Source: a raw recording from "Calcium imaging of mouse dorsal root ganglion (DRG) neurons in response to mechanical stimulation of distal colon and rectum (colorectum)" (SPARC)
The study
The authors remove the mouse colorectum with its spinal nerves and T12 to S1 DRGs still attached, keep them in 32–34°C Krebs solution, stimulate the colorectum mechanically and then chemically, and record which DRG neurons respond and where they lie.

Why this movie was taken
It is one of many recordings made ganglion by ganglion to map colorectal sensory neurons. It shows the L2 DRG of a female, 19.7 weeks, zymosan group. VGLUT2 neurons express the calcium sensor GCaMP6f (brighter when calcium rises). The stimulus, read from the file name, is probably graded distension (15 to 60 mmHg); onset times are not recorded. "Lyr1" in the name is not explained. Top panel: widefield fluorescence, reduced in size. Bottom panel: same field, aligned, each spot's rise over its baseline relative to its surroundings (black none, white 4%), lightly smoothed; it hides field-wide changes, and movement, focus shifts, debris or dust can light it up. 175 frames over about 35 s, one in 12 kept, so brief events may be missed. Scale not recorded. Only a small share of a ganglion's neurons serve the colon.

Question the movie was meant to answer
Do any neurons in this ganglion change calcium during the stimulus, and if so which, when and where?

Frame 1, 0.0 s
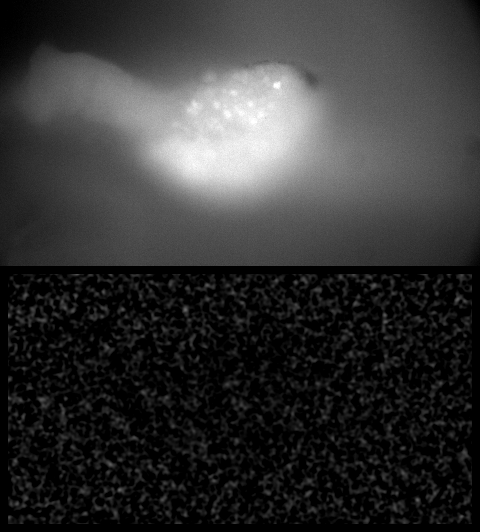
This L2 dorsal root ganglion houses the cell bodies of sensory neurons, a few of which may reach the colorectum through the lumbar splanchnic nerves; tracing in male mice finds most distal-colon neurons in L6, with fewer in S1 and T13 to L1 (PMC11263295), so colonic cells are probably rare here. Each neuron has one axon that splits, one branch running to its target organ and the other to the spinal cord. When distension stretches a colonic ending, mechanically gated channels should depolarise it. If the spikes invade the soma, voltage-gated calcium channels open there and GCaMP6f brightens within a fraction of a second, then fades more slowly. Most DRG neurons are glutamatergic, so VGLUT2-driven GCaMP6f labels many neurons that serve skin and muscle and should ignore the colon. Zymosan is commonly used to inflame the colon and sensitise its afferents, but one recording cannot test that.

The ganglion appears to be at rest. Round somata are resolved in its upper part, while the rest glows diffusely from neurons out of focus, and a nerve or root trunk leaves one end. The brightest somata, including one near the far edge, probably hold more indicator or have higher resting calcium; brightness alone does not mean firing. The change map shows only fine noise, with no soma-sized rise, so no neuron is detectably responding yet.

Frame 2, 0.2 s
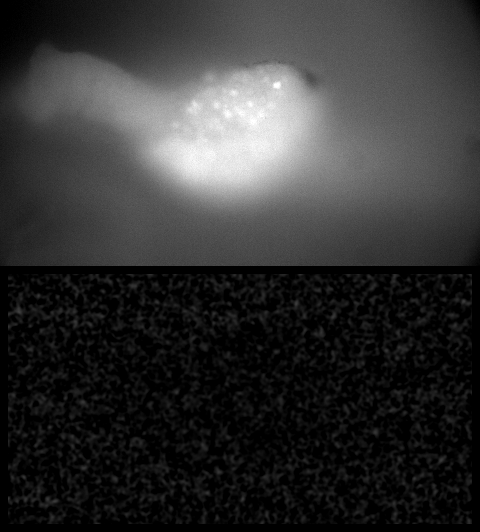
The ganglion's neurons stay at rest over these 0.2 s. The same somata, including the bright one near the far edge, keep their brightness relative to their neighbours, and the change map holds only fine grain, fainter than before, with no patch the size of a cell body. That fading covers the whole field, including regions with no tissue, so it reflects noise rather than falling calcium.

A burst of spikes in a colonic afferent would be expected to lift GCaMP6f in its soma within this interval and leave a signal that decays over several further frames, so none of the resolved neurons appears to have started a sizeable burst. A single spike, or activity in the blurred deeper cells, could still go undetected. Because the onset of distension is unknown, this quiet may simply precede the stimulus and does not show that these neurons are insensitive to stretch.

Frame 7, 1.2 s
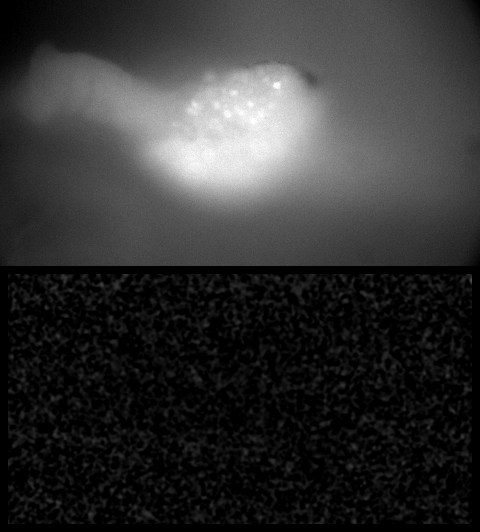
The ganglion's neurons remain quiet through this further second. No resolved soma, including the bright one near the far edge, brightens against its neighbours, and the change map shows only grain that reshuffles from frame to frame instead of persisting at one cell.

Such silence is expected of sensory neurons without a stimulus: DRG somata receive almost no synaptic input, so their spikes normally start at the peripheral endings, and most healthy afferents fire little at rest. Inflammation can add spontaneous firing in some colonic afferents, but none is detectable here. The steady bright somata fit the earlier reading that they hold more indicator or more resting calcium, since a brief burst should have risen and begun to fade within this second. Haze from out-of-focus neurons dilutes each cell's fractional change, so weak firing could still be hidden. The colon has probably not yet been distended enough to recruit these cells, if it has been distended at all.

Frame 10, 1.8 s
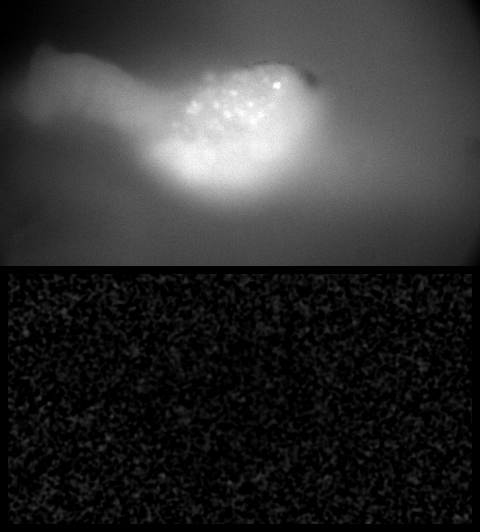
The ganglion's neurons stay quiet for another 0.6 s. No resolved soma, including the bright one near the far edge, gains brightness over its neighbours, and the change map's faint specks come and go over tissue and empty bath alike, so none marks a cell whose calcium is rising.

The lack of response fits either a colon that is not yet stretched or one held at a pressure too low to drive these cells. In other mouse work, many lumbar splanchnic afferents end in the serosa and mesentery and need strong stretch or probing, whereas low-threshold stretch-sensitive muscular endings are more common in the pelvic pathway. An L2 colonic neuron might therefore join only at the higher pressures, if any are in focus here. That remains a guess, because the frames do not show when or how far the colon was distended.

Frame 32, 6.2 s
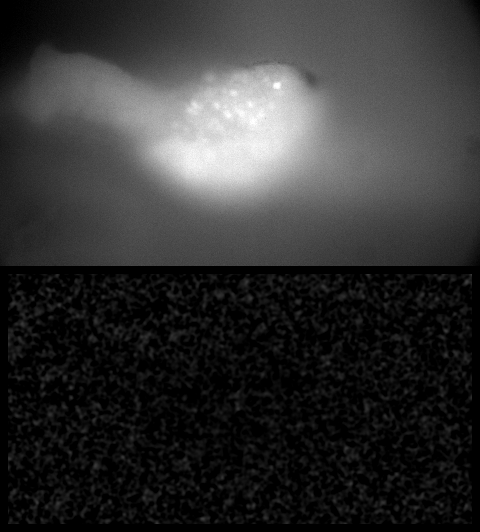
The ganglion's neurons stay quiet for another 4.4 s. The resolved somata, including the bright one near the far edge, hold their brightness relative to their neighbours, and the change map shows only shifting grain with no patch that stays on a cell body.

The longer silence says more than the earlier short intervals did. In other recordings, slowly adapting colonic afferents keep firing while the wall stays stretched, so calcium enters the soma faster than pumps and exchangers clear it, and GCaMP6f stays raised. A response like that starting in these seconds should have been visible in a focused cell. A rapidly adapting ending that fires only a few spikes at pressure onset could still be missed, and firing that was already steady when recording began could be hidden in the baseline. Most of these neurons probably serve other tissues, and any colonic ones in focus are either unstimulated or below threshold.

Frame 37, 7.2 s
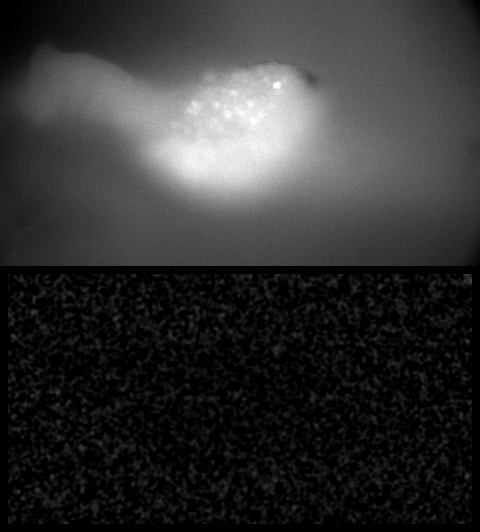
The ganglion's neurons show no clear calcium response over this second, but the bright soma near the far edge now deserves watching. A faint patch about the size of that cell body lies over it in the change map at the end of the interval, barely above the grain. The other resolved somata show no comparable patch.

If the patch is real, it could be the first calcium entry from a few spikes reaching that soma, and continued firing should make the cell itself brighten steadily against its surroundings over the next frames. Slight movement could look the same, because a very bright cell produces the largest false change when it shifts. The dark corner of the field, away from the ganglion, also lights up here, as it has on and off since about 1 s, so small shifts do reach the map. One faint frame therefore does not establish a response, nor that the cell serves the colon.

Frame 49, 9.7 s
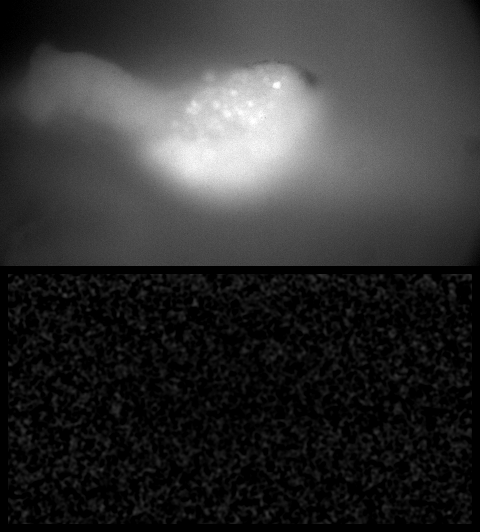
The ganglion's neurons show no convincing response over another 2.5 s, although the faint patch over the bright soma near the far edge does persist. It strengthens a little to about 9.3 s, while the flare at the field's dark corner sinks back. No other resolved soma gains a lasting patch or brightens against its neighbours.

Sustained firing in that cell should have raised the cell's own brightness as GCaMP6f stayed bound to calcium. Instead the soma does not brighten against its surroundings once its displacement is allowed for. From about 8 s the in-focus somata shift together by a small fraction of a cell's width, and the bright soma shows a lighter and a darker side, as a displaced cell would. The patch is therefore better read mostly as movement of a very bright cell, although a weak rise before the shift cannot be excluded. Most neurons in focus are probably unstretched, below threshold or wired to skin or muscle instead of colon.

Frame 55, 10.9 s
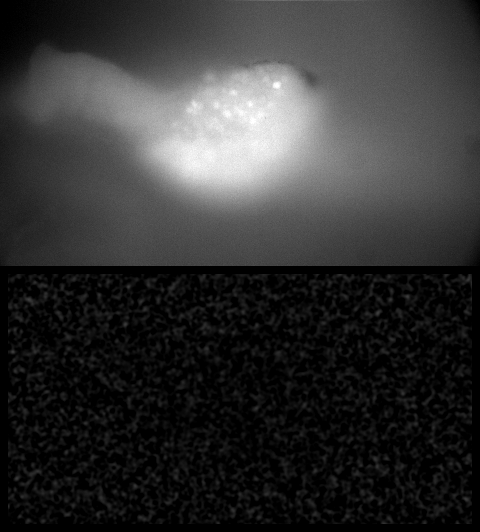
The ganglion's neurons stay quiet for another 1.2 s. The bright soma near the far edge and its resolved neighbours keep their relative brightness, and its patch in the change map weakens towards the grain. The somata remain slightly displaced, so the fading patch still needs no firing to explain it.

Nearly 11 s without a convincing rise means that no focused neuron has shown the calcium build-up expected from a sustained train of spikes beginning in this period. Isolated spikes, or activity in the blurred deeper cells, could still be hidden. The quiet says little about whether zymosan sensitised the colonic afferents: sensitisation would mainly lower the pressure needed to fire them or strengthen their firing, and the pressure at this moment is unknown.

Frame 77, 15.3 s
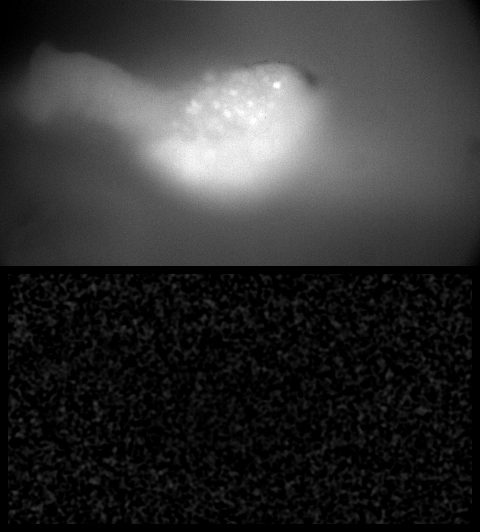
The ganglion's neurons stay quiet for another 4.4 s. The last trace of the patch over the bright soma near the far edge is gone by about 13.3 s, as the somata slide back towards their starting position, which supports movement as its main cause. Elsewhere the change map's specks reshuffle over ganglion, nerve trunk and empty bath alike, with none staying on a cell body.

A distension step that drove a focused colonic neuron strongly in this window should have left a soma-sized rise lasting several frames, so no such recruitment is evident by 15.3 s. Silence in the soma is not quite silence in the axon, however. In other work, spikes from the periphery can pass the branch point toward the spinal cord while only partly invading the cell body, or failing to, and little calcium then enters there. That could hide sparse firing, but nothing here points to it. The simpler reading is still that any focused colonic neurons are unstretched or below threshold, and that most of the others serve other tissues.

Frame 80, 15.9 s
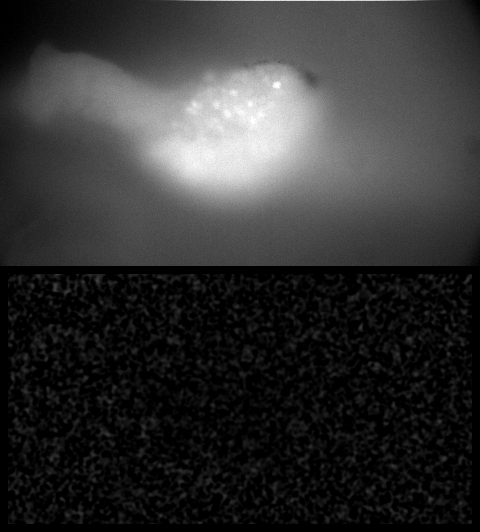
The ganglion's neurons stay quiet for another 0.6 s. The bright soma near the far edge and the resolved cells around it keep their relative brightness. The change map's grain reshuffles between frames, and a slightly denser fleck over the ganglion at the end of the interval is no stronger than flecks over empty bath, so it is not evidence of calcium entry.

This interval is long enough to show the rising phase of a strong burst starting within it, but too short to add much to the preceding silence. The resolved neurons are probably still near their resting calcium level, which pumps and exchangers hold far below that of the Krebs solution. Whether the colon is already stretched remains unknown, so the quiet cannot yet be read as a failure of these neurons to respond.

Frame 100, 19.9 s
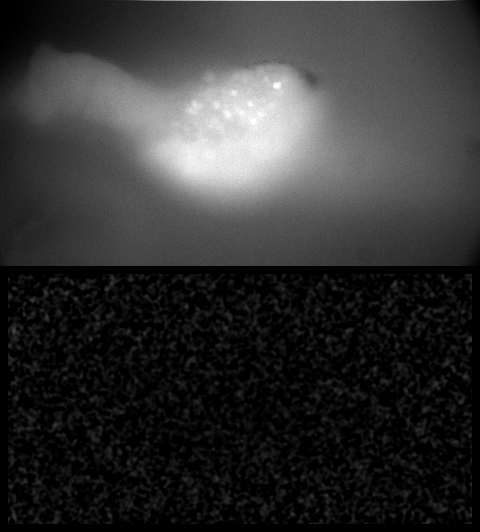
One small neuron may have fired briefly during these 4 s. At about 17.7 s a round spot, the size of a focused cell body, appears between the bright soma near the far edge and the ganglion's margin, about two cell widths from that soma. It rises by roughly 1% within a few frames and fades over about a second, as GCaMP6f does after a few spikes. The tissue does not jump as this happens, and neither the bright soma nor its other resolved neighbours brighten with it, so calcium entry is a better explanation than movement. One short event still does not show that the cell serves the colon.

A faint cluster at 17.3 s by the lower margin of the nerve trunk is gone by 17.9 s. It follows an edge, so noise or a slight shift of the trunk explains it better than calcium in axons. If the colon was stretched in rising steps during these 20 s, each higher pressure should have recruited further afferents in turn, and no such sequence appears. Either the effective pressures have not been reached, or few of these cells supply the stretched region.

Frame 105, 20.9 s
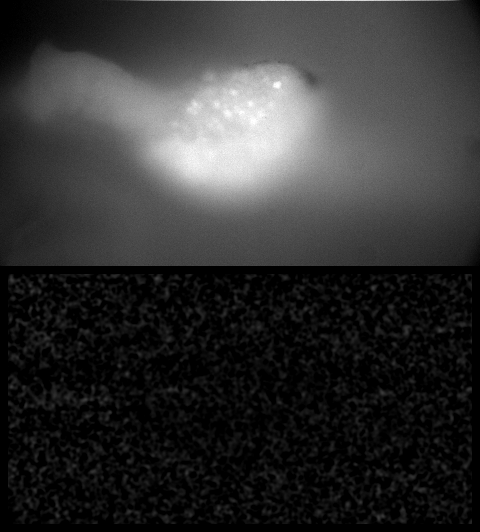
The ganglion's neurons stay quiet for another second, but the attached nerve trunk appears to shift slightly. The bright soma near the far edge and its resolved neighbours keep their relative brightness, with no cell-sized rise over any of them. At 20.9 s a faint band lies along the trunk's lower margin, about where the brief cluster appeared at 17.3 s, as the trunk's outline changes a little.

A band that follows an edge is what a small bend or focus change would produce, so its return supports the earlier reading of movement over calcium entering axons. Spikes in a few colonic axons would also be hard to see here, because each axon is thin, holds little indicator and lies among many inactive ones. The shift could come from a pull passed along the nerve by the moving colon, or simply from bath flow. It therefore cannot date the distension, though further movement could create false rises at the brightest somata.

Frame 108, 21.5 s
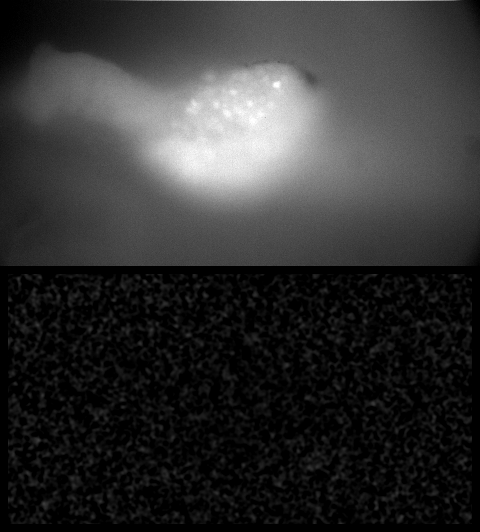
The ganglion's neurons stay quiet for another 0.6 s. The bright soma near the far edge and its resolved neighbours keep their relative brightness, and no rise in the change map stays on a cell body.

The faint band along the nerve trunk's lower margin weakens at 21.1 s and is lost in the grain by 21.3 s, while the trunk's outline again differs slightly. Its fading does not by itself separate movement from calcium, because GCaMP6f can also dim within a few hundred milliseconds after a brief burst. The band's place along an edge, with no focused soma brightening alongside it, still makes a small shift of the trunk the likelier cause. If a pull from the distending colon moved the nerve, it was not accompanied by detectable firing in these cells, but the cause of the movement remains unknown.

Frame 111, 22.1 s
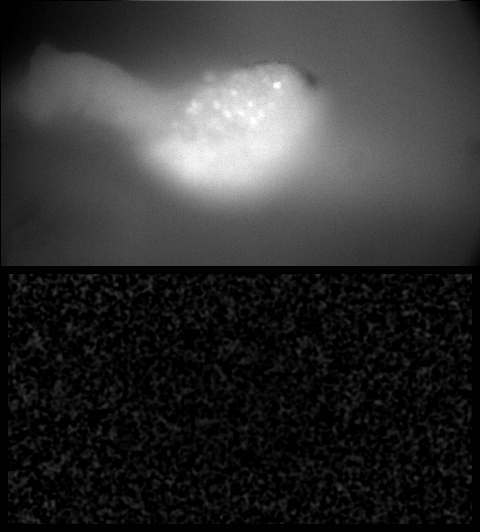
The resolved neurons stay quiet for another 0.6 s, but a faint broad rise begins near the ganglion's upper edge. By 22.1 s a patch lies between that edge and a bright soma in the middle of the group, about half a percent up and barely above the grain. It could be calcium entering a dim or slightly deep neuron, but it starts while the preparation is shifting, so movement is at least as likely. A faint fleck also lies near the outer end of the nerve trunk. The image now shows a thin blank strip at its side margin, as expected if the tissue moved and was shifted back into register.

The bright soma near the far edge keeps its relative brightness. The frames do not reveal whether the colon, the bath flow or something else pulled on the tissue. If the colon is being stretched, any sharply focused neuron that supplies it has not fired enough to build up visible calcium in its soma.

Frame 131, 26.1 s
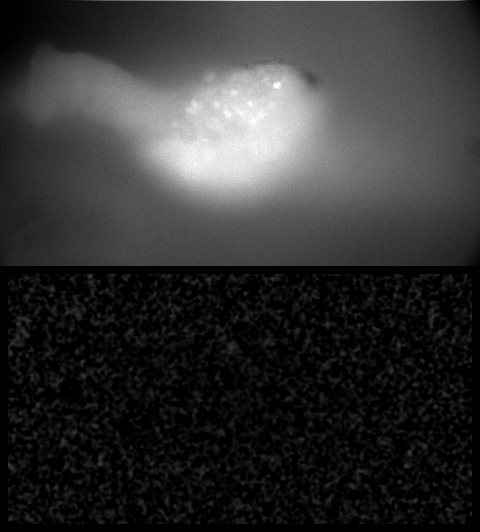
The broad patch near the ganglion's upper edge persists through these 4 s, so one dim or deep neuron there may be holding raised calcium. It stays about half a percent up, is strongest near 25.9 s at about 0.7%, and lies between the edge and the bright soma in the middle of the group. That soma does not brighten, and the bright soma near the far edge stays unchanged.

Firing at a low rate could hold GCaMP6f up like this, with haze and defocus diluting and spreading the signal. The tissue is also moving: the somata sit about half a pixel out of place from 22.5 to 25 s, then jump. By 26.1 s they are close to their starting position and the patch remains, which weakens simple displacement as its cause. A small tilt or change of depth near the edge could still produce it. The patch has no clear cell outline, so it does not establish a response, or that any cell there supplies the colon.

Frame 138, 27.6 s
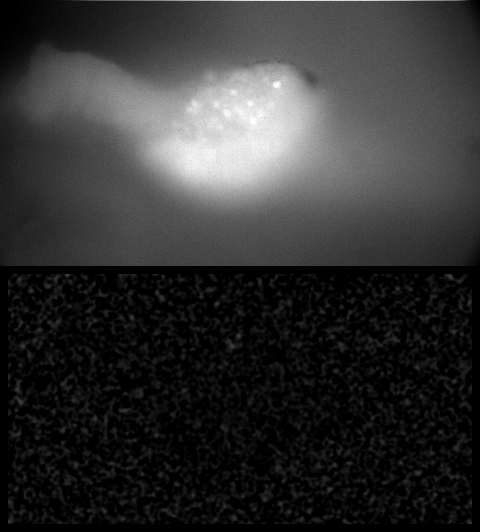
The patch near the ganglion's upper edge holds, neither growing nor fading clearly. It stays about 0.7% up from 26.1 to 27.6 s while the in-focus somata sit close to their starting position for most of the interval. Noise should have reshuffled, and a plain displacement should have gone when the tissue came back, so a real rise in a dim or slightly deep neuron becomes more plausible.

If it is calcium, low-rate firing could be adding entry about as fast as pumps clear it, with the signal diluted by haze. A strong burst would have climbed more steeply and then decayed. A lasting tilt or change of depth near the edge could leave a similarly steady patch, and the patch still has no sharp outline. The other resolved neurons, including the bright one near the far edge, show no comparable rise.

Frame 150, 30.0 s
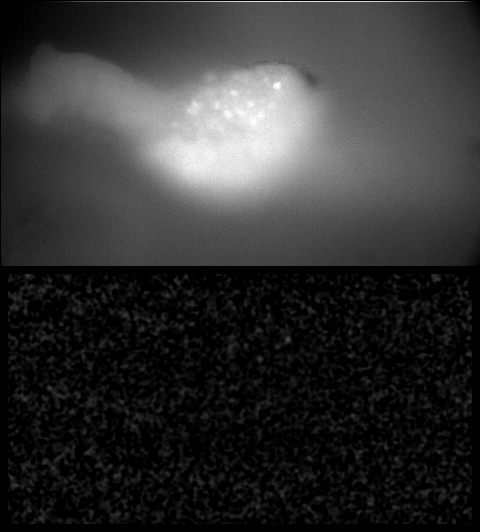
A small neuron near the ganglion's margin now probably takes up calcium. From about 28.5 s a round spot grows between the bright soma near the far edge and the margin, reaching about 1.4% above its baseline by 30.0 s. It is as wide as the focused somata and stays fixed in the tissue. The gradual climb fits repeated firing: in similar mouse recordings GCaMP6f transients in DRG somata last 1 to 2 s and add together when spikes come faster than about one every two seconds (PMC6513768).

The tissue is jumping slightly in these seconds, shown by a blank strip along the image's side, but the spot does not follow the jumps and has no darker partner, as a displaced cell would. No other soma brightens with it, so calcium is the likelier cause. Whether stretch of the colon drove it is unknown. The patch near the upper edge weakens only to about half a percent and stays broad, so it remains uncertain.

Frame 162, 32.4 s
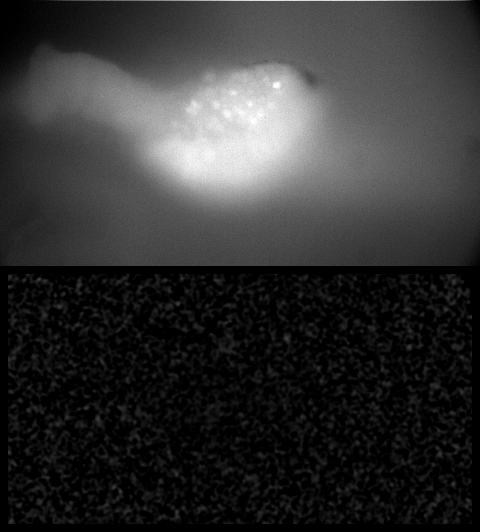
The small neuron near the margin, beside the bright soma, goes through two rises. Its signal peaks at about 1.5% at 30.4 s, falls by half to about 31.4 s, then climbs again to about 1.2% at 32.0 to 32.4 s. A fall by half in about a second matches GCaMP6f clearing once spikes slow, and the second rise would mean that firing picked up again. The registration jumps several times in this interval without the spot changing in step, and the bright soma and the other resolved cells keep their relative brightness, so movement explains it poorly.

The patch near the upper edge stays about half a percent up, broad and without a cell-shaped outline. It does not follow the small neuron's rises and falls, so the two need not share a cause. A weak band along the nerve trunk's lower margin around 30.4 to 30.8 s fits slight movement there. The frames still do not show what pressure the colon was under.

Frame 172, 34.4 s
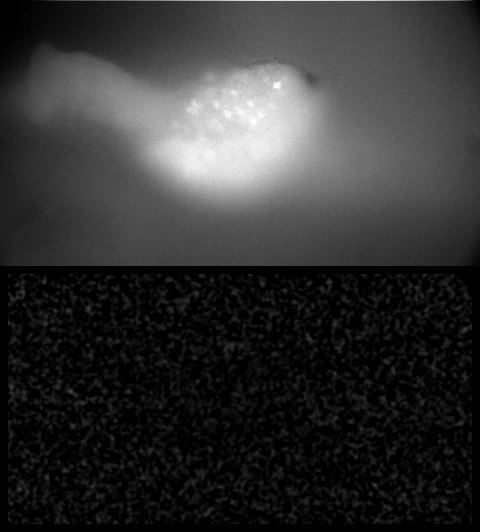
The small neuron beside the bright soma returns to rest. Its signal falls from about 1.2% at 32.4 s to about 0.2% by 34.0 s, a decay of 1 to 2 s like that reported for GCaMP6f in mouse DRG somata (PMC6513768). Firing has probably stopped or become too sparse to add up. The patch near the ganglion's upper edge dips near 33 s and recovers by 34 s, still broad and without a cell's outline. A short streak at the nerve trunk's lower margin appears at 33.0 s, is gone by 33.4 s, and returns weakly at 34.0 to 34.4 s. It flickers along an edge, as small movements would make it do.

So far one focused cell has probably responded, and no bright soma has joined it. Most of the others probably serve other tissues, or the stretch did not reach their threshold, if it occurred. Without the pressure trace, the small cell's rise cannot be told apart from spontaneous firing.

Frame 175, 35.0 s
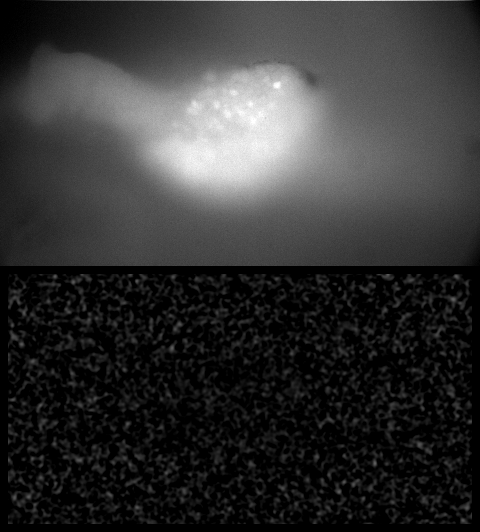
The ganglion's neurons end the recording at or near rest. The small neuron beside the bright soma is back at its baseline, and the bright soma and its resolved neighbours keep their relative brightness. The patch near the upper edge weakens from about 34.6 s and is lost in the grain at 35.0 s, and the streak at the nerve trunk's lower margin is gone by 34.8 s. Grain strengthens at 35.0 s over bath and tissue alike, as in the first frame, so it is noise, probably from less averaging at the recording's ends, and not calcium entry.

The answer for this field is a sparse one: one small focused neuron near the margin showed a probable calcium rise, a patch near the upper edge stays unresolved, and the other focused somata showed no sustained build-up. That fits a ganglion in which few neurons supply the colon. Without the pressure trace, the small cell's firing cannot be tied to stretch, and silent colonic afferents cannot be told from neurons serving other tissues.

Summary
Sensory neurons in this L2 ganglion keep their cell bodies far from the tissues they sense. Stretch of a colonic ending should open mechanically gated channels and trigger spikes. Where those spikes invade the soma, calcium channels open and GCaMP6f brightens, then fades as pumps and exchangers clear the calcium.

One small cell probably showed that sequence. Between the brightest soma and the ganglion's margin, a round spot the width of a focused soma brightened by about 1% near 17.9 s and faded within about a second. From about 28.5 s it climbed to about 1.5% at 30.4 s, fell by half, rose again at 32.0 to 32.4 s and was back near baseline by 34 s. It did not follow the tissue's small shifts. A broader patch near the upper edge rose by about half a percent from 22 s and lasted almost to the end. It began as the tissue moved, so it is uncertain. A patch over the brightest soma from 7 to 13 s, and brief signals along the nerve trunk's margin, are better explained by movement.

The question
The movie answers partly. One neuron, near the margin beside the brightest soma, probably changes calcium, briefly near 17.9 s and more strongly from about 28.5 to 33.6 s. A dim or deep neuron near the upper edge may hold raised calcium from 22 s, but movement is not excluded. The other focused somata show no sustained rise. In similar recordings of lumbosacral ganglia a single spike usually lifted GCaMP6f by more than 3% and faded in 1 to 2 s (PMC6513768). The smaller signal here suggests weak filling, haze or slight defocus, and single spikes in such cells could be missed. Whether distension drove the small neuron is not shown, because its timing is not recorded.

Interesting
1. The small neuron rises late and in two waves. It could be a high-threshold afferent recruited by stronger stretch, as many splanchnic afferents are (PMC6288476), or it could fire spontaneously. I am fairly sure of the rise, not of its cause. A pressure trace and repeated distensions, with and without lidocaine on the nerve, would decide.

2. Other recordings of the same ganglion show that its neurons can respond. During mucosal shear in this field, and during distension at another focus, a soma at a matching place near the upper edge brightened by about 1.6% and for several seconds, yet it stays quiet here. The cell may have failed to reach threshold this time, or its firing may not be locked to the stimulus. Repeats at one focus would tell.

3. The uncertain patch near the upper edge also lights up for about 2 s late in the shear recording. That could mark a dim neuron out of focus, or a place where the tissue deforms easily. A calcium-insensitive co-label and recording at a slightly deeper focus would separate the two.

